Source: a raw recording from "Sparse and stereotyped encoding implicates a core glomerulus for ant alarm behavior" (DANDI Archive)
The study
The authors image odour-evoked calcium signals in the antennal lobe, the brain's first smell centre, of living clonal raider ants (Ooceraea biroi). They ask how alarm pheromones are represented across its glomeruli and how alike this is between individuals. Ants received alarm pheromones, general odorants or paraffin oil (negative control).

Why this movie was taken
It is one of many recordings, not chosen for what it shows, and may be uneventful. A worker 97-104 days into adulthood received the alarm pheromone 6-methyl-5-hepten-2-one (3%) from 2.3 to 7.3 s. Olfactory sensory neurons express GCaMP6s (ObirOrco-QF2, 15xQUAS-GCaMP6s), which brightens as calcium rises in their axons. Right antennal lobe; up is lateral, right is anterior, though the picture may be rotated or mirrored. Left: fluorescence, dim planes brightened. Right: largest rise over the first two volumes among the planes, black 0% or less to white +253%; falls are not shown. Two-photon maximum projection of 8 of 33 planes (35-140 µm deep, 15 µm apart), so depth is lost. 40 volumes, about 1.2 s apart, 0 to 47.18 s; 0.385 µm per pixel. Sideways shifts were corrected; depth drift and bleaching were not. Movement or drift can cause speckle, patches or bright edges at right. No glomeruli are labelled.

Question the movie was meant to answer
Does calcium in the sensory axons change around the odour, and if so where, when and for how long?

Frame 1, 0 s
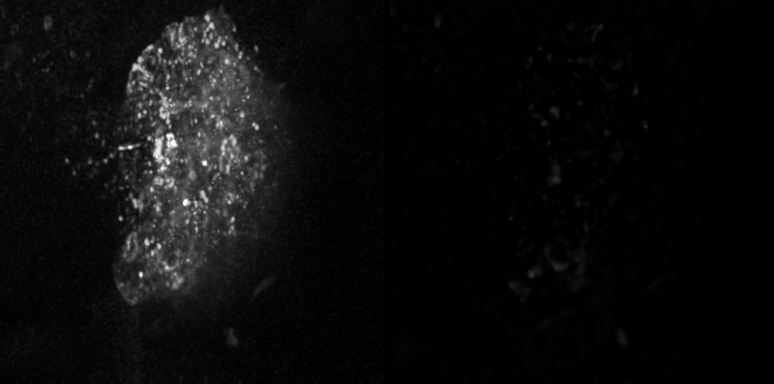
The glowing lobe is the ant's antennal lobe, seen through the terminals of its olfactory sensory neurons. Their cell bodies sit in the antenna, and their axons enter the brain and branch inside glomeruli, where they synapse onto projection neurons and local interneurons. In insects generally, neurons sharing a receptor converge on the same glomerulus, so an odour becomes a spatial pattern of activity; clonal raider ants have about 500 glomeruli. When odorant opens receptor-Orco channels, spikes reach the terminals and calcium enters through voltage-gated channels. GCaMP6s reports that entry, with a decay slow enough to be followed at 1.2 s per volume. The experiment asks which terminals the alarm pheromone recruits, and for how long.

No odour has arrived yet, so the axons are at rest. Their resting fluorescence fills the lobe as a diffuse neuropil glow, with rounded, rimmed patches that are probably glomeruli and many bright puncta, perhaps axonal swellings or autofluorescent granules. A thin, bright process at one edge may be an axon bundle. The change map is nearly dark, as expected when this volume helps define the baseline; its weak specks probably reflect noise or slight movement, though spontaneous activity cannot be excluded.

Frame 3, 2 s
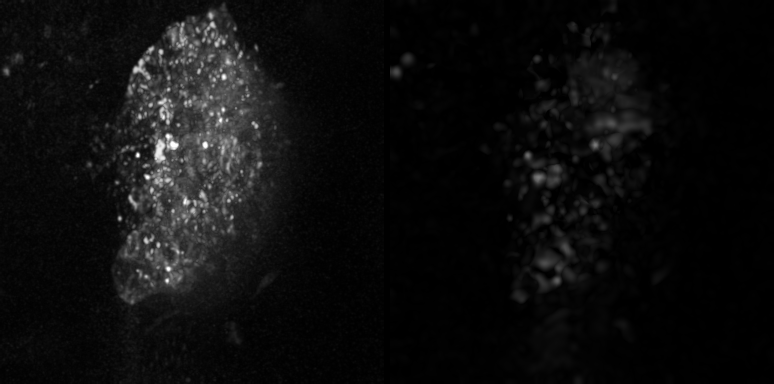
The brain has probably shifted in depth around valve opening, so an axonal calcium response cannot yet be separated from movement. This volume falls at about 2.4 s, and a whole volume takes 1.2 s, leaving at most about a second for pheromone to reach the antenna and for spikes to raise calcium in the terminals. Weak, patchy rises now cover much of the lobe. The step looks sudden partly because the first two volumes define the baseline and so must appear nearly dark. Movement had already begun before the odour: a punctum about 3 µm wide beside the posterior edge is absent at 0 s, appears at 1 s and brightens now. The beaded process nearby dims and loses its outer beads without vanishing, many other puncta are exchanged, and new spots appear well outside the lobe. Axons do not rearrange in about a second, so different tissue has probably entered the sampled planes, perhaps through muscle contraction or haemolymph pumping.

The smoother rise at the lobe's anterior-lateral side, if the stated orientation holds, reaches about 40% and could include early calcium entry, but fainter patches nearby at 1 s preceded the odour. A true response should persist or grow in the same glomeruli, then recover.

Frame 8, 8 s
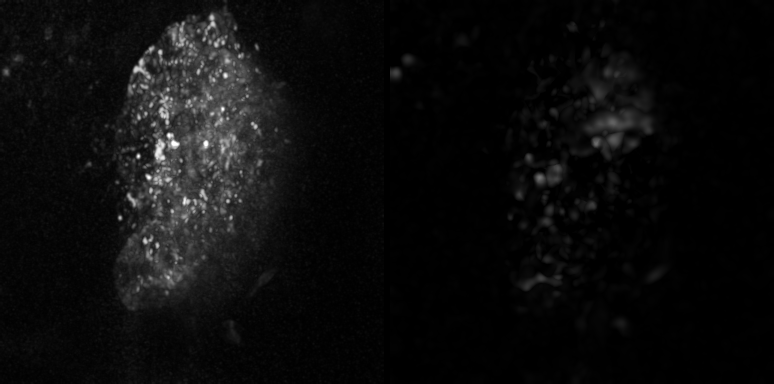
A small group of sensory terminals at the lobe's anterior-lateral side is now a candidate for an odour response. The smooth rise there persists at about 40-50% in every volume of the odour pulse, while small rounded patches along its posterior-medial border, probably glomeruli, become clearer from about 6 s. Sustained receptor-driven spiking could keep calcium entering these axons, and the rise remaining at 8 s, just after valve closure, would fit lingering calcium and GCaMP6s's slow decay.

Movement remains a serious alternative. Most of the band's rise was already present at 2 s, around valve opening, and it gained little during five seconds of odour; a lasting depth shift would also leave a steady rise. A pair of rounded patches farther posterior is plainly unstable. Its posterior member is clear at 2 s, nearly gone at 4 s and back by 5-6 s, while its two-lobed anterior member peaks at 5 s and dims at 6 s. GCaMP6s in terminals would not normally switch off and on so abruptly, and spots outside the lobe fade and return too, so tissue is probably moving through the sampled planes. There is no convincing lobe-wide activation. Calcium should fall in the coming seconds with the odour gone; a displacement need not.

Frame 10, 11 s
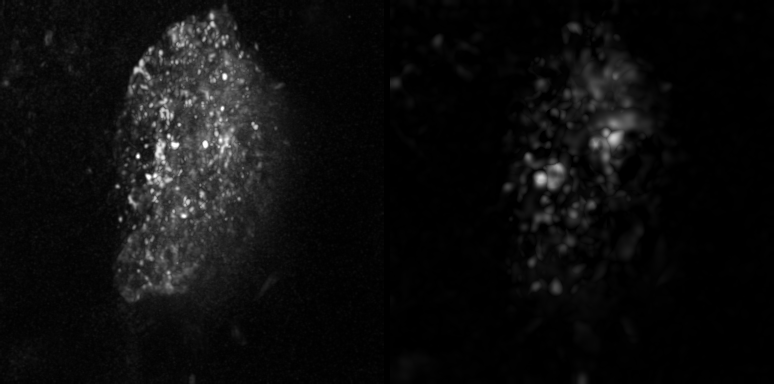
The sensory terminals do not show the simple decline expected once the pheromone valve has closed, which weakens the case that these rises are odour-evoked calcium. The smooth anterior-lateral band edges up to nearly 60% at 10 s and holds there at 11 s. The largest rounded patch along its medial border nearly doubles within the last volume, from about 80 to 150%, and the paired, probably glomerular patch farther posterior also brightens, nearly four seconds after valve closure.

GCaMP6s decay could explain a lingering signal, but not growth this late. Lingering odour or rebound firing could cause it, yet movement is more likely: over the last step, puncta are exchanged across the lobe, its medial end changes texture, spots beyond its posterior and anterior-medial edges fade, and the lobe's fine texture departs further from its starting pattern. The brain has probably slid further through the sampled depths, exposing brighter glomeruli. The band's persistence separates the candidates no better, since lingering calcium and lasting displacement would both hold it up.

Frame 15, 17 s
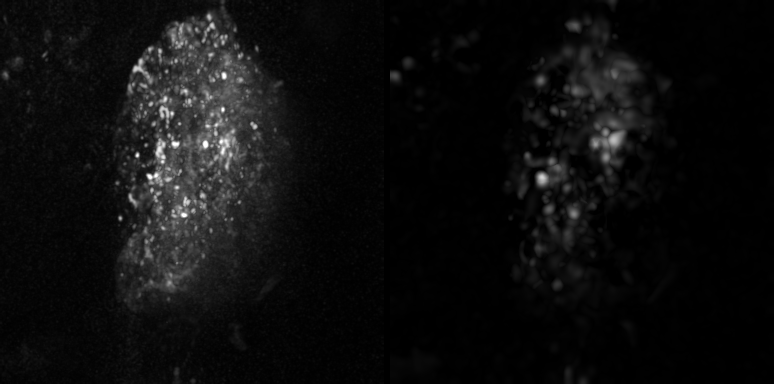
The sensory terminals dip and recover together, which points to tissue returning partway toward its starting depth rather than to calcium clearing. The largest patch on the border of the anterior-lateral band falls from about 150% at 12 s to 94% at 15 s, then climbs back to about 136% by 17 s, nearly ten seconds after the valve closed. The posterior member of the paired patch also dips at 15 s and partly recovers by 16 s, and the band loses about a fifth. Over the same volumes the lobe's fine texture becomes more like that at the start, most of all at 16 s, and then diverges again. A fall on its own could have been taken for recovery from odour; the rebound with no new odour argues against that, although fluctuating firing cannot be ruled out.

The paired patch also splits in behaviour. Both members are bright at 12 s, then the anterior one more than halves by 13 s, nearly vanishes at 16 s and reappears at 17 s, while its neighbour stays clear. A small spot within the band-border cluster shows at 15 and 17 s but not at 16 s. Such shared swings more likely mean the brain is rocking in depth, perhaps from muscle or haemolymph pumping. The onward slide seen at 11 s has partly reversed.

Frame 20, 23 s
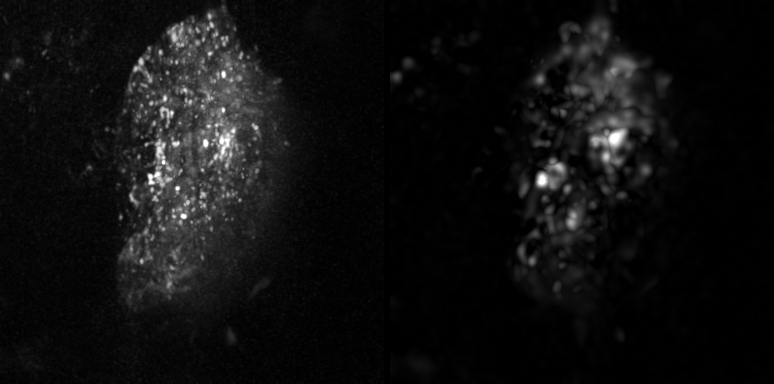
The sensory terminals move further from a simple odour response: the strongest rises jump nearly 11 s after the valve closed, when GCaMP6s should be returning to rest. The largest patch bordering the anterior-lateral band goes from about 136% to 205% in a single volume at 18 s and then stays near 190-220%. In the paired posterior patch, the anterior member doubles at the same moment and now stays, so its earlier flicker has eased. The band strengthens later, from about 46% at 19 s to 72% at 23 s.

Tissue motion is probably setting much of this pattern. At 18 s the lobe's fine texture makes its largest departure from the starting pattern so far and does not return, while the medial end brightens and then fades by 19 s. The posterior member of the pair and a patch lateral to the band are stronger at 21 and 23 s than at 22 s, when a thin process and a spot outside the lobe's anterior-medial edge weaken. Shared swings of this kind suggest rocking in depth around a new, more displaced position. Late calcium entry from lingering pheromone or spontaneous firing remains possible in the persistent patches.

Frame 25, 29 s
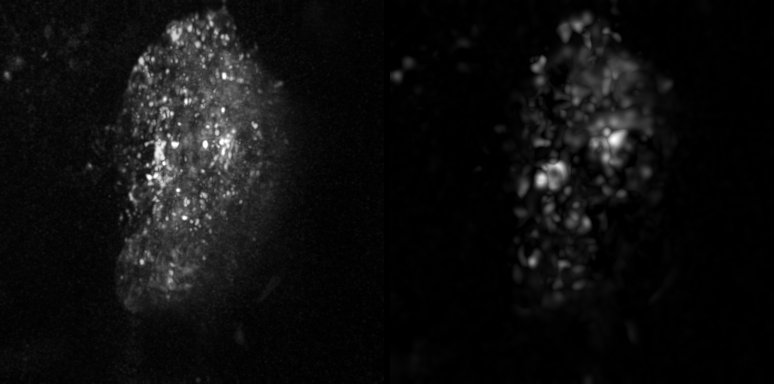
The antennal lobe appears to switch between two tissue positions rather than produce a new calcium response. At 23, 24 and 27 s, the posterior member of the paired patch and a patch lateral to the anterior-lateral band are strong. At 25, 28 and 29 s both weaken, while the anterior member becomes a fuller ring, spots appear at the lateral tip and the medial end shows a sharper border. Such distant sites swapping together within one volume, then returning to nearly the same pattern, fits rocking in depth, probably driven by muscle or haemolymph pumping, better than independently firing axons.

The anterior member's ring could be a glomerulus cut through its outer region, to which many sensory axons are mainly restricted in honeybees (PMC4148592). It is clear only in the change map, however; the fluorescence there shows clustered puncta, so uneven replacement of baseline tissue could also draw a ring. The brightest patch bordering the band stays strong in both positions, so its terminals may hold raised calcium, but a plateau over 20 s after valve closure equally fits lasting displacement.

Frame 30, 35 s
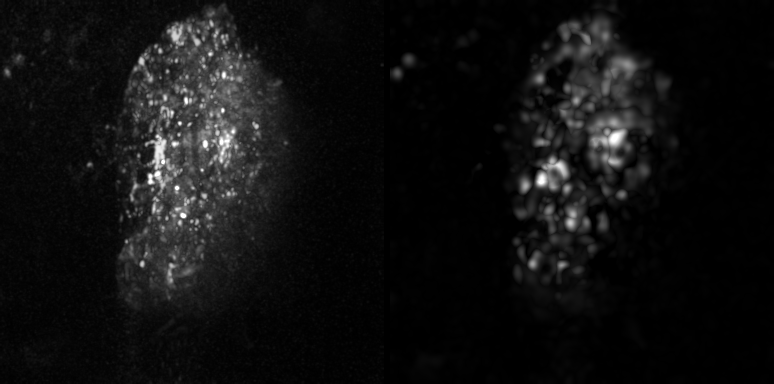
The antennal lobe makes a brief, larger excursion at 34 s, most likely a brain movement rather than a burst of calcium in sensory axons. Its medial end brightens along a sharp, curved edge and several elongated patches light up there, while the thin process outside the lobe disappears. By 35 s that edge has dimmed again. Terminals could in principle fire together, but GCaMP6s would not normally clear so much signal in one volume, and calcium cannot remove a process.

The 29 s picture of two alternating positions was too simple: at 35 s the tissue does not return to its 31-33 s pattern. The process stays missing from its old place, and rises remain more widespread through the medial half, so slow drift probably continues beneath the jolts. The brightest patch bordering the anterior-lateral band and the paired posterior patch persist throughout, nearly 28 s after valve closure, with no decay that would point to a fading odour response.

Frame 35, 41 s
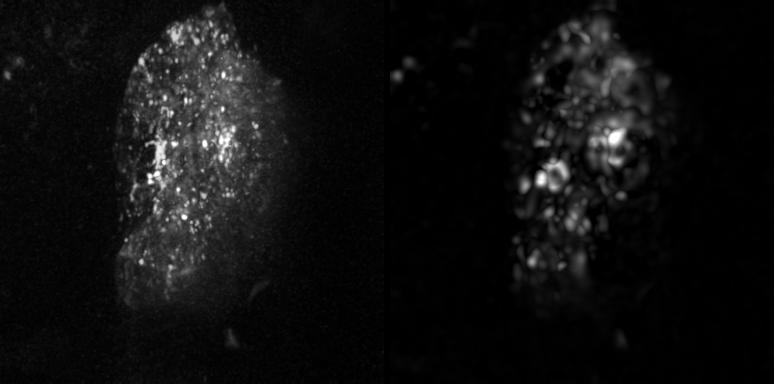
The antennal lobe keeps a slightly more displaced position after its 34 s jolt, and its sensory terminals show no new activation. A thin process beside the lobe's anterior-medial edge is visible again from 36 s, with a small spot nearby that is strongest at 41 s, so the largest part of the excursion has reversed. The scattered rises in the medial half do not fall back to their level before the jolt, however, and they swell again at 40 s. The lobe's fine texture also goes on diverging from its starting pattern, so slow drift probably continues beneath the jolts. Rocking persists too: at 41 s the medial end looks smoother, and a spot near the posterior-lateral edge that brightened at 36 s fades.

The brightest patch bordering the anterior-lateral band and both members of the paired posterior patch hold nearly steady, over 33 s after valve closure. GCaMP6s alone would not retain a brief calcium rise this long. Sustained firing could maintain it, but a lasting shift from the baseline depth explains the plateau more simply. The steadiness of these patches shows that much the same tissue now stays in view, not that its calcium is high.

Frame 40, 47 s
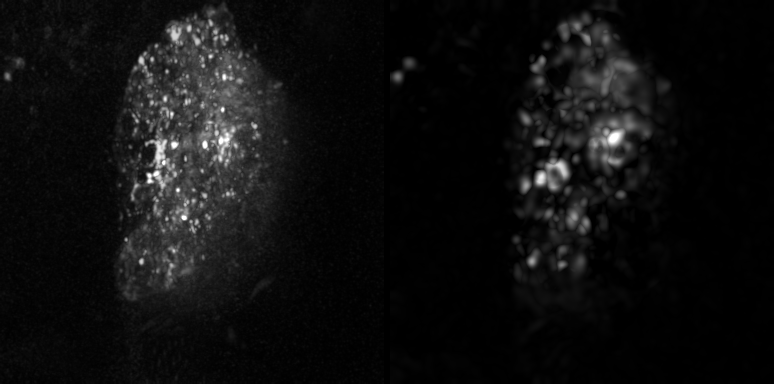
The antennal lobe keeps rocking on top of slow drift, with no new activation of its sensory terminals before the recording ends. At 41 and 46 s, the spot beyond its anterior-medial edge is clear while a posterior-lateral rise is weaker. At 44 and 47 s this reverses and the tissue shows a second, closely matching pattern; 45 s is intermediate. At 42 s the lobe makes a larger excursion that matches neither, with many medial rises swelling for one volume. Independently firing axons would be unlikely to coordinate with a spot outside the lobe.

The brightest patch bordering the anterior-lateral band and the paired posterior patch persist to 47 s, about 40 s after valve closure, with only small fluctuations. Across the recording their rises have closely followed how far the rest of the lobe's texture departs from its starting pattern, so prolonged firing remains possible but a lasting depth displacement probably explains most of this plateau. The band follows that departure less tightly, yet it too ends stronger than during the odour. The movie therefore identifies no glomerulus with a convincing odour-timed rise and recovery, though motion could have hidden a weak or brief response, especially in the early band.

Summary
Olfactory sensory neurons carry odour information from the antenna into antennal-lobe glomeruli; spikes let calcium into their terminals, and GCaMP6s brightens. At 0 s the axons show resting fluorescence across the neuropil. By 1 s, before the odour, puncta are already being exchanged, and at 2 s, around valve opening, weak patchy rises appear with new spots outside the lobe, so the brain has probably shifted in depth. A smooth anterior-lateral band persists through the pulse at about 40-50%, while a posterior pair of patches flickers from the start. After the valve closes at 7.3 s, patches bordering the band and the pair brighten by 11 s, dip together around 15 s as the lobe moves partway back toward its starting pattern, then jump at 18 s. The brightest border patch holds near 200% or more to 47 s. Distant sites swing together throughout, with larger excursions at 34 and 42 s. Probably the brain drifted to a displaced depth and rocked around it.

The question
The movie answers this only partly. Fluorescence changes around the odour, but those changes cannot be assigned securely to axonal calcium. The border patch and pair rise in step with how far the rest of the lobe departs from its starting texture, and never recover. In another trial with the same ant and odour they vanish for a volume or two whenever the lobe returns to its starting pattern, even during the pulse at 6 s, and are strongest long after it. Displacement is therefore the better explanation. The band is the remaining candidate: it follows movement less tightly here, but it began around valve opening, is stronger at 47 s than during the odour, and was below 20% during the pulse in the repeat trial. By contrast, in another ant given ethanol, patches rose during the pulse and faded away by about 30 s. No convincing lobe-wide activation appears. Two other alarm pheromones activate few glomeruli in this species (PMC11265976), so a sparse, weak or brief response could be hidden, and duration cannot be measured.

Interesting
First, the anterior member of the posterior pair forms a ring in the change map, clear at 47 s. Sensory terminals may concentrate in this glomerulus's outer region, as in honeybees (PMC4148592). Confidence is low, since the fluorescence itself shows clustered puncta rather than a clear ring and movement can brighten edges. Single-plane stacks with a synaptic counterstain would test it.

Second, the lobe alternates between two tissue positions, especially at 23-29 and 41-47 s, on top of slow drift. Muscle contraction or haemolymph pumping may push the brain. I am fairly confident of the motion, not its cause. Faster imaging with a calcium-insensitive red marker, while filming the body or blocking muscle, would separate these; sampling every 1.2 s could disguise a faster rhythm.

Third, bright puncta fill the neuropil and dominate resting fluorescence. They could be axonal swellings with more sensor or calcium, or autofluorescent granules, perhaps age-related in a worker about 100 days old. Confidence is low; total lobe GCaMP6s fluorescence did not differ between workers of 15-20 and 60-61 days (PMC11265976), but puncta were not the measure. Ants without GCaMP, young and old, and spectral imaging would distinguish these.

